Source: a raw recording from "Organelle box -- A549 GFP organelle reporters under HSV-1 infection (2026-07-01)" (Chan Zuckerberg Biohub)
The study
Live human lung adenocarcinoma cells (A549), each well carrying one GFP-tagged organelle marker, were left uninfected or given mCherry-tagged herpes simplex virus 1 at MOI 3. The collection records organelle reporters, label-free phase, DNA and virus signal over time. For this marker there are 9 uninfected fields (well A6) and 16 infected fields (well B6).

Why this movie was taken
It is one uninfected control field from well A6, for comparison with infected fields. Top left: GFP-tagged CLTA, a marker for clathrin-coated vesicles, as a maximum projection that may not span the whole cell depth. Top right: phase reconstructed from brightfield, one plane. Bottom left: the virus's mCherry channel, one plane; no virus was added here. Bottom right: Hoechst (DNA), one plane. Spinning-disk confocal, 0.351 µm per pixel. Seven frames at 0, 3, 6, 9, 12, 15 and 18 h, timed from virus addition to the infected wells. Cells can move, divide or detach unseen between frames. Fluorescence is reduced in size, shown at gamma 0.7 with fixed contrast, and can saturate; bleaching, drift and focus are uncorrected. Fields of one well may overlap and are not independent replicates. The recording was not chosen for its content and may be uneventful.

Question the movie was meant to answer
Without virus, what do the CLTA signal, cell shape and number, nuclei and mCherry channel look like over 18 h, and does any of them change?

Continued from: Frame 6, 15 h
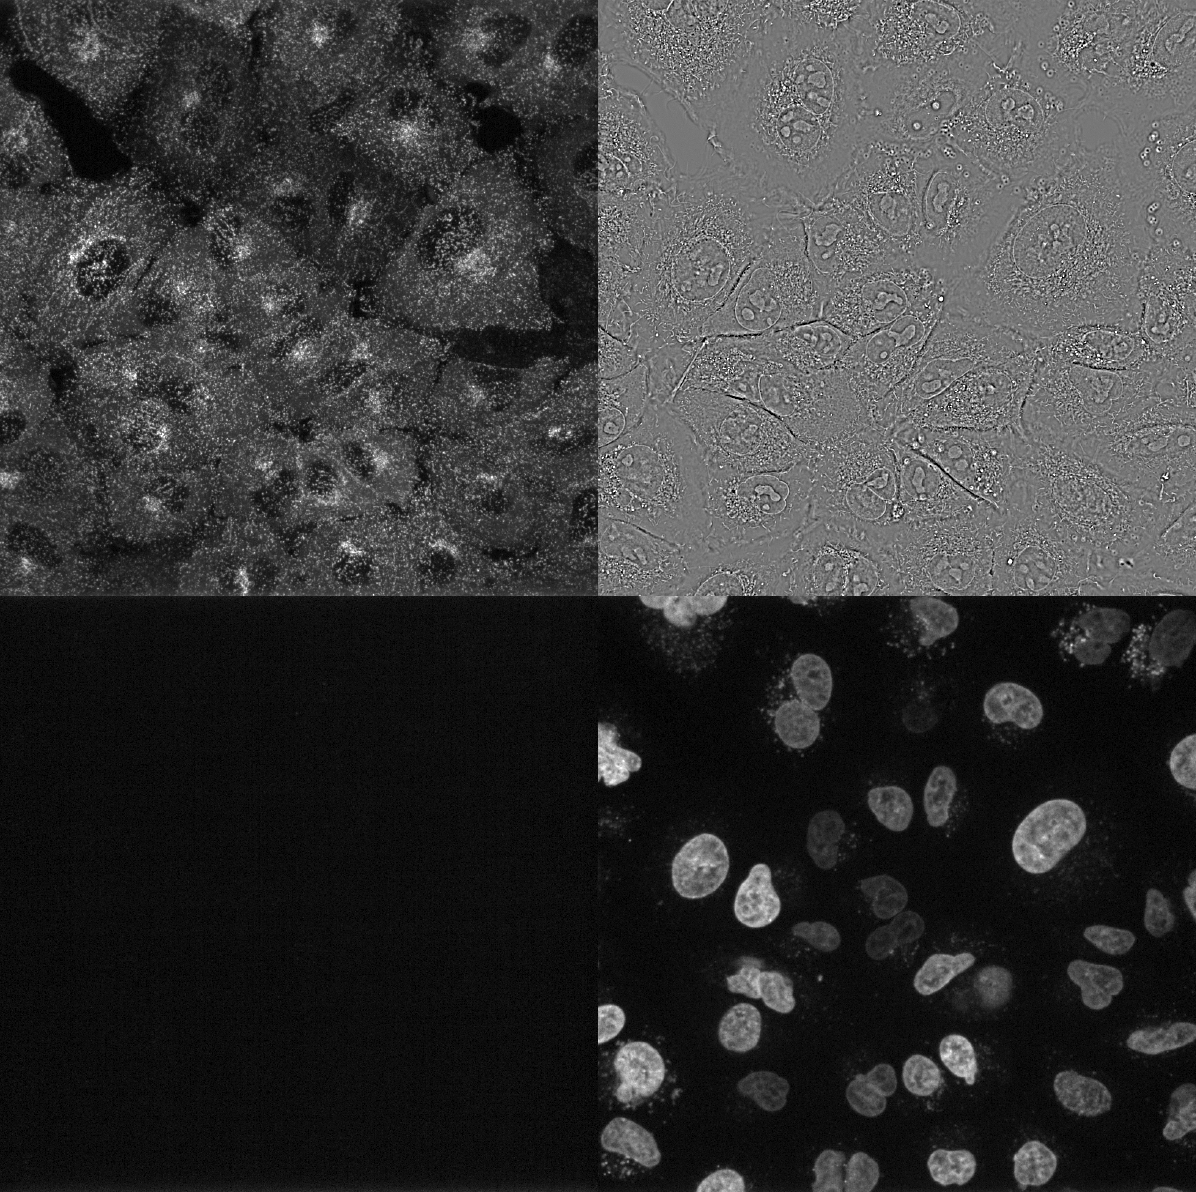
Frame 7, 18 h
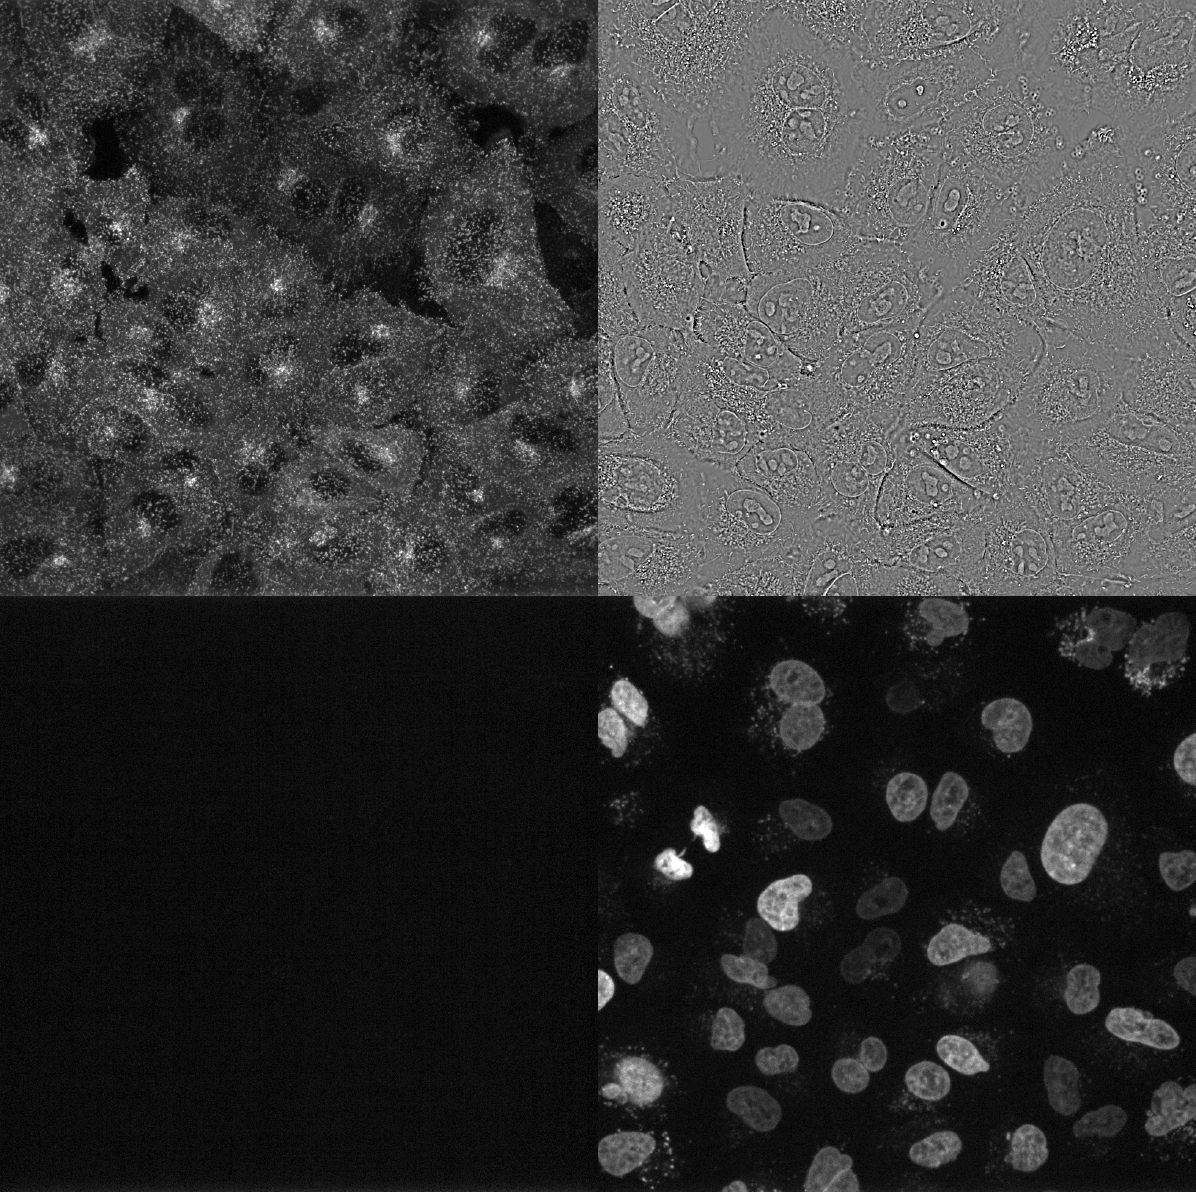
Proliferation continues, and one division shows a sign of imperfect chromosome segregation without virus. The large, smooth oval nucleus in the broad cell at left has been replaced by two compact, very Hoechst-bright masses with thin DNA strands reaching toward each other, most likely telophase with a chromatin bridge. The strand fades almost to background midway, so it may be very fine, broken or partly out of plane. Each mass already sits in a spreading daughter with its own CLTA cluster, so cytoplasm and clathrin-bearing organelles are being shared out, with gaps where the mother had been flat. In HeLa cells under replication stress such bridges led to micronuclei and nuclear buds (PMC2851613); squeezing remains another route here.

Two more divisions probably occurred. At lower right, the coarsened oval nucleus has given way to two dimmer ones, each near a CLTA cluster. At lower left, the round nucleus beneath the touching pair has become two smaller ones, each with a cluster. The touching nuclei themselves have separated and smoothed, which favours division, although crowding makes identities uncertain.

Migration has closed the upper-left slit to a small hole, and the large right-hand cell has narrowed. Over 18 h the cells divided and crowded together, yet CLTA kept its puncta-and-cluster layout in interphase and mCherry stayed empty.

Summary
Clathrin coats form where cells take up cargo at the surface and sort it in the Golgi and endosomes. CLTA showed both likely pools throughout: scattered puncta and dense clusters beside nuclei. Around that stable layout, the cells migrated, spread and divided. At 0 h they formed loose islands with wide gaps; by 3 h the spindle cell had contracted and others were reshaping. One cell was rounded in mitosis at 6 h. By 9 h it had become two spread daughters with puncta and re-formed clusters, and a neighbour had divided too. Another division was complete by 12 h, with a probable one at the border, and two more were probable by 15 h, one of them in a very low-CLTA cell. At 18 h one cell was in telophase with thin DNA strands between its daughters, and two others had probably divided. Spreading, migration and proliferation joined the islands by 9 h and nearly sealed the sheet by 18 h. Lobed nuclei were present from the start, and one pair kept sharing a cluster, probably in a binucleate cell.

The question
The movie answers this clearly for this field, but only partly for the control population. Nuclei in view rose from about 28 to 50, though lobes and migration across the border make this approximate, and cell cover rose from about 66% to 99%. CLTA kept its interphase layout: mean signal within cells stayed within about 7% of its 0 h value, and detected puncta stayed near 8–9 per 100 µm². The one rounded cell was too CLTA-poor to show a mitotic change clearly. Nuclei varied in shape from 0 h, and some changed shape after division. One channel did drift: mean nuclear Hoechst fell by about 37%, including in nuclei that did not divide, so dye loss, dilution or bleaching must be allowed for when infected nuclei dim. The mCherry channel stayed at background in every frame. Two other fields of this well also filled in, dimmed in Hoechst (by 34–41%) and stayed mCherry-empty, whereas one infected field gained clear mCherry from 9 h and lost cell cover. Fields of one well are not independent replicates, and 3 h steps miss most mitoses.

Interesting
1. Thin DNA strands stretch between two compact masses at 18 h, and lobed nuclei are common without virus. Segregation errors could produce some lobes, but one dumbbell nucleus smoothed by 15 h, favouring squeezing there, and a lobed low-CLTA nucleus was probably replaced by two smooth daughters. I am fairly confident of a bridge, less so that it is unbroken, and unsure of its link to lobing. Imaging every few minutes in z-stacks with H2B and lamin markers would test it.

2. Hoechst-dim nuclei gave similarly dim daughters (6–12 h). A549 cultures contain a minority of Hoechst-effluxing cells with raised ABCG2 (PMC6000669, PMC2234429), so dim lineages might have high efflux. The culture-wide fading, focal depth or DNA content could also contribute; confidence is low. An ABCG2 inhibitor should brighten them, and H2B or fixed DNA staining would control for DNA content.

3. The large right-hand cell's nucleus enlarged from about 270 to 470 µm² over 0–18 h without dividing. Its in-plane Hoechst rose until 6 h and then levelled off while the area kept growing. It could be in a long S/G2 phase, becoming polyploid, or flattening. The growth is real in plane, but its cause is uncertain. A FUCCI reporter, nuclear volume and DNA content would separate these.

